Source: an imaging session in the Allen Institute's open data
# Inhibitory neurons in visual cortex signal a motionless picture for a minute and pulse when the mouse licks or fidgets

A mouse that is still learning to wait can create an experiment nobody planned. This one was supposed to lick when a pattern of stripes changed orientation. She also licked about every three seconds when it had not, and each premature lick postponed the next change. The same motionless stripes therefore stayed on the screen for as long as 77 seconds, far longer than the second or two usual in studies of vision.

Visual neurons are known for adapting to things that stay the same. Yet the inhibitory neurons in her primary visual cortex kept signalling which pattern was present for as long as it lasted. They signalled its orientation and, apparently, where its stripes lay. On top of this steady pattern, nearly all of them surged together when she licked or fidgeted. After 34 minutes she largely stopped working, and the visual signal carried on almost unchanged.

## The cells and the task

Inhibitory interneurons are a minority of cortical cells. They release GABA and control when and how strongly their excitatory neighbours fire. Parvalbumin cells mainly inhibit cell bodies, somatostatin cells inhibit dendrites, and VIP cells mainly inhibit other interneurons. Neurogliaform cells, common near the surface, spread a slower inhibition. Other work has found that most of these classes are only weakly selective for orientation and that their activity depends on arousal (Bugeon and colleagues, Nature, 2022).

In this four-month-old female, inhibitory cells of all classes were targeted with the calcium indicator jGCaMP8s, so the classes cannot be told apart. A two-photon microscope followed 514 cells for an hour, about nine times a second. They lay in eight planes, 38 to 296 µm deep, under one patch of cortex 400 µm wide. Activity is given as ΔF/F, the percentage by which a cell's fluorescence exceeds its baseline.

The task was an early stage of the Allen Institute's change-detection training. A static grating stayed on the screen with no blank intervals and occasionally switched between vertical and horizontal (taking zero degrees as vertical, the usual convention), 253 times in all. A prompt lick earned water. Each orientation came in two versions, here called A and B, one rotated by 180 degrees from the other. The rotation keeps the orientation and presumably shifts the light and dark stripes.

While working, the mouse answered 85 of 87 test changes, typically in about 0.4 seconds. Her habit of licking would by itself have caught about half. She was far from expert: she aborted 82% of trials by licking early, and she also licked on 9 of 13 trials in which nothing changed. After quitting she answered only 14 of 150 changes. She fidgeted on her wheel but almost never ran.

## 1. The population holds the picture without fading

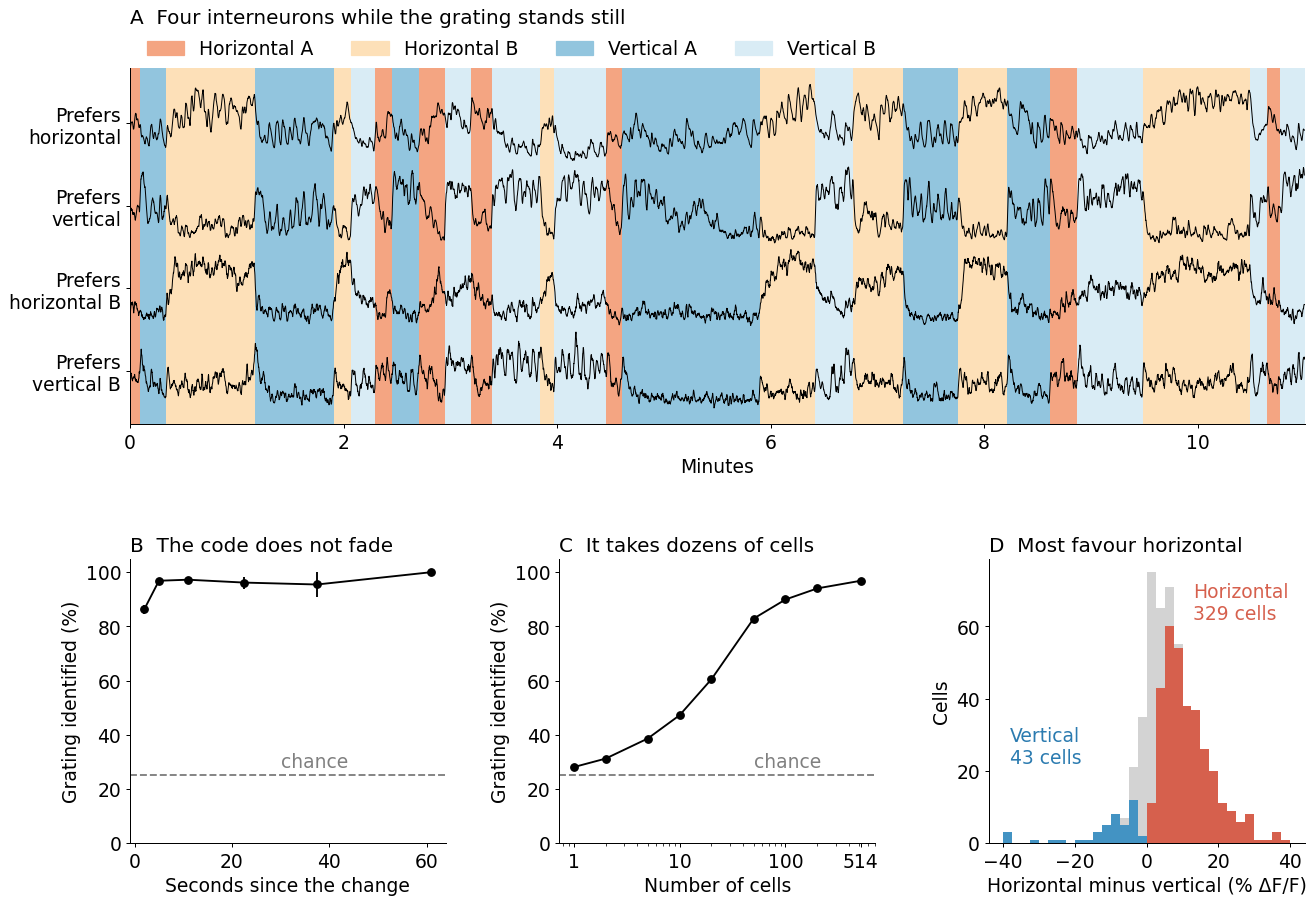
Some interneurons stepped up when their preferred grating appeared and stayed up until it left. Panel A shows four of the clearest. Most were subtler, but from three seconds after a change onward, 465 of the 514 cells (90%) distinguished the two orientations or the two versions of one.

One second of population activity was enough to identify which of the four gratings was showing, on presentations the readout had never seen. Chance is 25%. Accuracy was 97% at 3 to 7 seconds after a change, 96% at 15 to 30 seconds and 95% at 30 to 45 seconds (panel B). It was perfect in the nine presentations that lasted beyond 45 seconds. The readout had learned only from seconds two to five, so the same pattern of cells carried the message early and late. That pattern was at least as strong at 20 to 30 seconds as at two to five. Individual cells could sag, as the second cell in panel A does during the longest presentation, without the population losing track.

The message was spread thinly. A randomly chosen cell gave 28% correct, ten cells gave 47%, fifty gave 83% and two hundred gave 94% (panel C).

The probable source is continuing input from the eye. The pattern switched with the screen, so nothing here requires memory. Small eye and body movements may keep refreshing the retinal image, and the longest presentations all came while the mouse was licking. Licking was not needed over shorter spans, though. In 72 presentations with no licks and a still wheel, the grating was identified 94% of the time four to five seconds after it appeared. Whatever sustains it, the inhibitory network does not return to a neutral state between changes. Each new picture arrives in a circuit still configured by the old one.

## 2. Far more interneurons favour horizontal stripes than vertical ones

The sustained preferences were lopsided. Horizontal gratings were favoured by 329 cells and vertical gratings by only 43, a ratio of nearly eight to one (panel D above; grey marks cells with no reliable preference). Mean activity sat at 23% ΔF/F under horizontal stripes and 17% under vertical ones, though without a blank screen, excitation by one cannot be told from suppression by the other. In every plane, between half and three quarters of the cells favoured horizontal.

Behaviour does not explain this. Both orientations earned the same reward, and the mouse licked, moved and succeeded about equally under each. The split was 293 to 37 while she worked and 267 to 33 after she quit, and individual cells kept their preferences across that divide (correlation 0.86). It was 180 to 22 in presentations with an almost motionless wheel. Stray light from the neuropil, the mesh of fibres around each cell, does not explain it either. Deliberately subtracting too much of that light still left 256 cells against 88.

Many interneurons are known to pool input from excitatory neighbours with assorted preferences. Pooling cancels individual quirks but preserves any bias the neighbours share, so a modest excess of horizontal drive could become a nearly unanimous preference among inhibitory cells. That is the likely mechanism, although excitatory cells were not recorded. The bias may also be local. Only two stripe positions were shown for each orientation, and the horizontal edges may simply have fallen more favourably on this patch's small part of the visual field.

## 3. Interneurons register where the stripes lie, and form a rough map

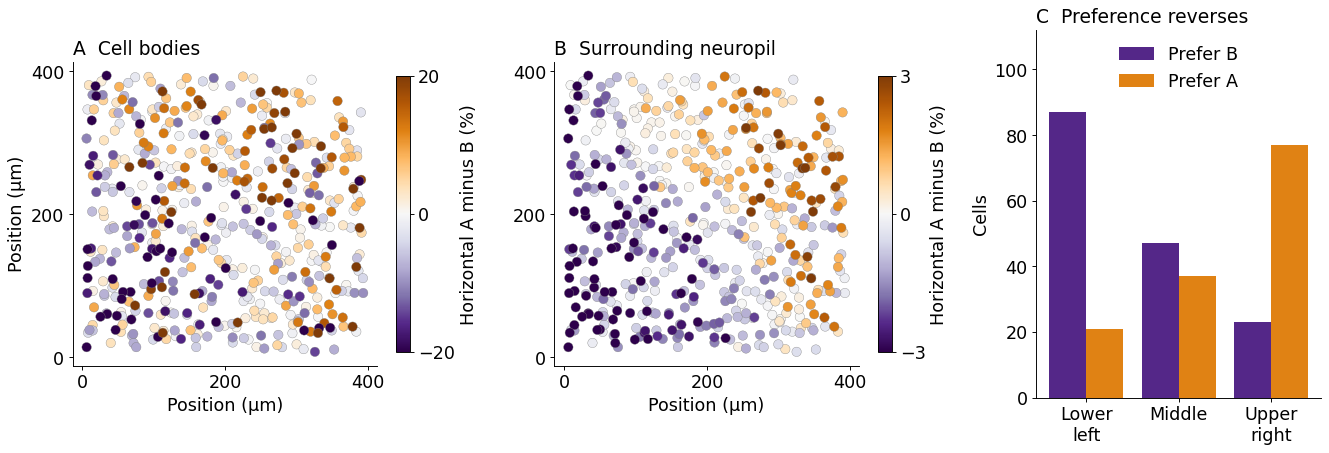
A cell that reported only orientation would treat versions A and B alike. Most did not. The two horizontal gratings were distinguished by 292 cells (57%) and the two vertical gratings by 182 (35%). For the typical cell, the difference between the two horizontal versions was as large as the difference between horizontal and vertical, about 7% ΔF/F. These preferences also survived the mouse's quitting, with correlations of about 0.8 or more between the two parts of the session.

For horizontal gratings, preference depended on where a cell sat. The maps show the patch from above with all depths overlaid. In the third of the patch toward one corner, 87 cells preferred B and 21 preferred A. In the opposite third, about 240 µm away, 23 preferred B and 77 preferred A. The map was noisy: position correlated with preference at 0.33, where shuffled positions gave at most 0.15. But it ran in much the same direction in six of the eight planes, and in both parts of the session.

The neuropil, whose light here comes from inhibitory axons and dendrites, showed a smoother version of the same map. The cells were not merely reflecting it. Their differences were about four times larger in absolute brightness, and their map survived, weakened, when the neuropil was over-subtracted. Light leaking from the screen is also a poor explanation, because neighbouring cells often changed in opposite directions.

The probable cause is the cortex's map of visual space. In the published protocol each stripe is 12.5 degrees wide (Garrett and colleagues, eLife, 2020). If one side of the patch looks at a dark stripe while the other looks at a light one, shifting the stripes will reverse their roles. On this reading, the sustained inhibitory activity is partly a coarse copy of the image.

One result does not fit so easily: the vertical gratings produced at most a faint map among the cell bodies (correlation about 0.1). A possible reason is that head-fixed mice make their rapid eye movements almost entirely sideways (Miura and Scanziani, Nature, 2022). Such movements would smear vertical stripes across the retina and leave horizontal ones in place. This is a guess, since eye position was not available.

## 4. Almost every interneuron pulses when the mouse licks or fidgets

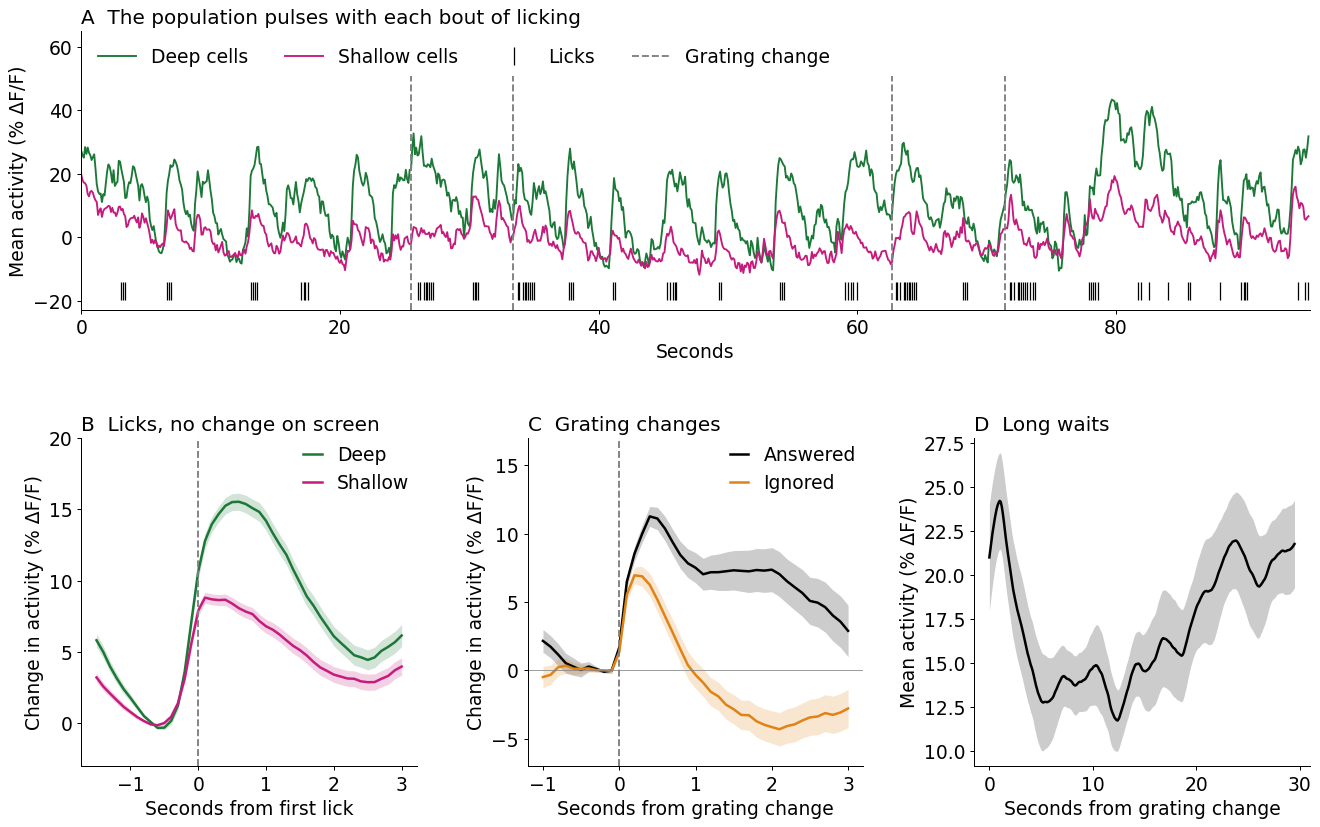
While the mouse worked, her unrewarded bouts of licking came a median of 2.9 seconds apart, and the inhibitory population rose and fell with them (panel A). Across 377 bouts well separated from any change on the screen, 489 cells (95%) became more active and only 8 became less active. The population rose on 89% of these bouts.

The pulse began about a quarter of a second before the tongue reached the spout, at roughly the time the wheel began to twitch. It peaked about half a second after contact and stayed above half its height for almost two seconds (panel B). At 12% ΔF/F above the preceding lull, it was larger than the 7% evoked by rotating the entire grating when the mouse ignored it. It reached about 15% in deep cells and 9% in shallow ones. The signal was so widely shared that five random cells distinguished a lick bout from a pause with 81% accuracy, against a chance level of 50%.

The pulse was not specific to licking. Ninety twitches of the wheel with no lick recruited much the same cells (correlation 0.73 across cells). Most came after she quit, and only then did they outdo a lick bout. Nor did the lick pulse simply scale with movement. It was nearly as large in the quarter of bouts with the least wheel motion as in the quarter with the most, 11% against 13%. Brain motion is an unlikely cause, because it should dim many cells as it brightens others. The surrounding fibres shared much of the pulse: with all neuropil light subtracted, 404 cells still rose, but deliberate over-subtraction left 254 rising and 187 falling.

Over the whole session, licking and wheel movement accounted for 17% of the typical cell's fluctuations beyond what the screen explained. The wheel alone captured nearly all of this, and licking alone only about 2%. The screen accounted for 5% beyond what movement explained. Movement outweighed these four gratings in 80% of the cells.

The likely driver is a broadcast signal accompanying brief arousal and the start of action, carried by acetylcholine, noradrenaline or feedback from other areas. Licking probably marks these fluctuations more than it causes them. When the mouse later sat still, pairs of cells remained almost as correlated as when she worked, 0.24 against 0.26.

## 5. Quitting leaves the first response to a change nearly intact

Changes that the mouse ignored still excited 314 cells (61%) and suppressed 11; 214 remained excited with all neuropil light subtracted. The population reached half its peak within a tenth of a second and peaked at about a quarter of a second. Twenty random cells detected an ignored change with 84% accuracy, and the whole population with 99%.

In the first 160 milliseconds, before the mouse could answer, the response was 7.2% ΔF/F for answered changes and 6.2% for ignored ones. That difference was only marginally reliable. Hardly any individual cell showed it convincingly, and the same cells responded in both cases (correlation 0.84). The sustained code also carried over: a readout learned while she worked identified the grating 95% of the time after she quit.

The large difference came later (panel C above). Two seconds after an answered change, activity was still about 7% ΔF/F above its starting level. After an ignored change it was about 4% below. Ignored switches to vertical left it 8% lower, while the equally frequent switches to horizontal left it back where it began and took about four seconds to establish their higher level.

The quick response probably reflects input arriving from the thalamus and local excitatory cells, which needs little engagement. The late excess coincides with licking and drinking and need not represent a decision. The mouse's failures therefore do not seem to reflect a loss of the visual signal in these cells. Perhaps she had drunk enough, since she also ignored 7 of 11 free drops of water. Nearly all ignored changes came late in the hour, so engagement and elapsed time cannot be fully separated.

## 6. Activity sinks and then climbs back during a long wait

Adaptation should make activity run down under an unchanging picture. Here it fell for the first five seconds or so after a rewarded change, stayed low until nearly 20 seconds, and then climbed (panel D above). In the 21 waits longer than 30 seconds while she worked, mean activity rose from 14% ΔF/F at 6 to 12 seconds to 21% at 24 to 30 seconds. That brought it back to about its level before the change, 19%. It rose in 17 of the 21 waits. In all, 137 cells climbed reliably and 6 declined.

The climb was larger in waits where the mouse grew more restless (correlation 0.69), but more movement does not explain the average rise. Licking fell over the same interval from 1.0 to 0.7 licks per second, and average wheel motion did not increase.

The simplest reading is recovery from a lull after drinking. In later stages of this task, VIP cells are known to ramp up when an expected image fails to appear, though on a far shorter timescale (Garrett and colleagues, 2020). The slow climb might likewise reflect arousal building as a reward becomes overdue, or it could be a slow response to the picture itself. Every one of these waits began with both a new grating and a reward, so the session cannot decide. With so few waits, this is the most tentative finding.

## 7. Deep cells follow the screen more, and shallow cells act in episodes

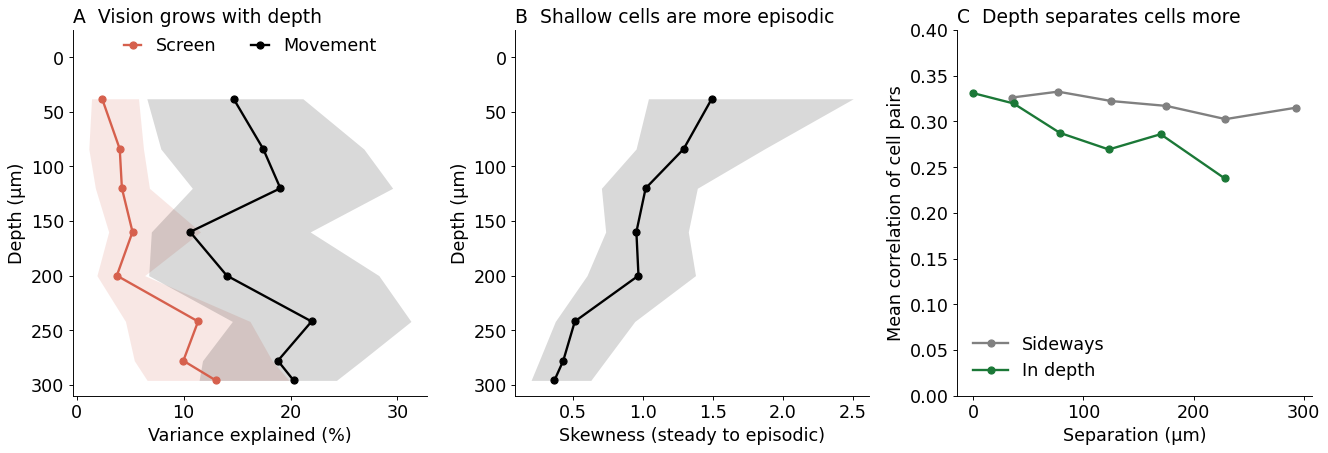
Movement mattered at every depth, but vision gained ground below 200 µm (panel A; lines show medians and bands the middle half of cells). The screen explained 3 to 4% of the fluctuations of shallow cells, at 38 to 120 µm, and 11% for deep cells, at 242 to 296 µm. Movement explained 17% and 20%. An ignored change excited 49% of shallow cells and 82% of deep ones, and the gap remained among cells with equally noisy signals. The topmost plane broke the trend, with 68% of its cells responding, twice the share just beneath, but most of that excess vanished with all neuropil light subtracted.

The style of activity changed too. Deep cells fluctuated continuously around a raised level, whereas shallow cells stayed low and made occasional large excursions. Skewness, which measures this lopsidedness, fell from 1.5 in the top plane to 0.4 in the bottom one (panel B). Few cells were truly sparse. Only 45 had a skewness above 2, and 35 of those lay in the top two planes. A typical cell made a large excursion a little under twice a minute, each lasting about two seconds.

Cells shared much of their activity. A single common fluctuation carried a third of the variance, and 92% of pairs were positively correlated. Close neighbours correlated at 0.33. About 230 µm of sideways separation reduced this only to 0.30, while the same separation in depth reduced it to 0.24 (panel C).

A changing mixture of cell types is the probable explanation. Parvalbumin and somatostatin cells become more common with depth, and drifting gratings almost always excite those that respond. Interneurons that send more of their axon into the surface layer tend to fire during arousal (Bugeon and colleagues, 2022), although here the lick pulse was larger in deep cells. Assigning those identities to the cells here remains a guess.

## What the session adds up to

In this one patch of one mouse, inhibitory activity had three separable parts. A brief burst marked each change. A lasting pattern, spread over hundreds of cells, described what was on the screen. A shared pulse, readable from a handful of cells, accompanied the animal's own actions. The two visual parts hardly depended on whether she used them.

The recording does not show what this inhibition does to excitatory cells, and because some interneurons inhibit others, more inhibitory activity need not mean more net suppression. One possibility is that the lasting pattern offsets the steady drive from a familiar scene, leaving excitatory cells ready to report the next change. Recording both populations during the same long waits would test that idea.

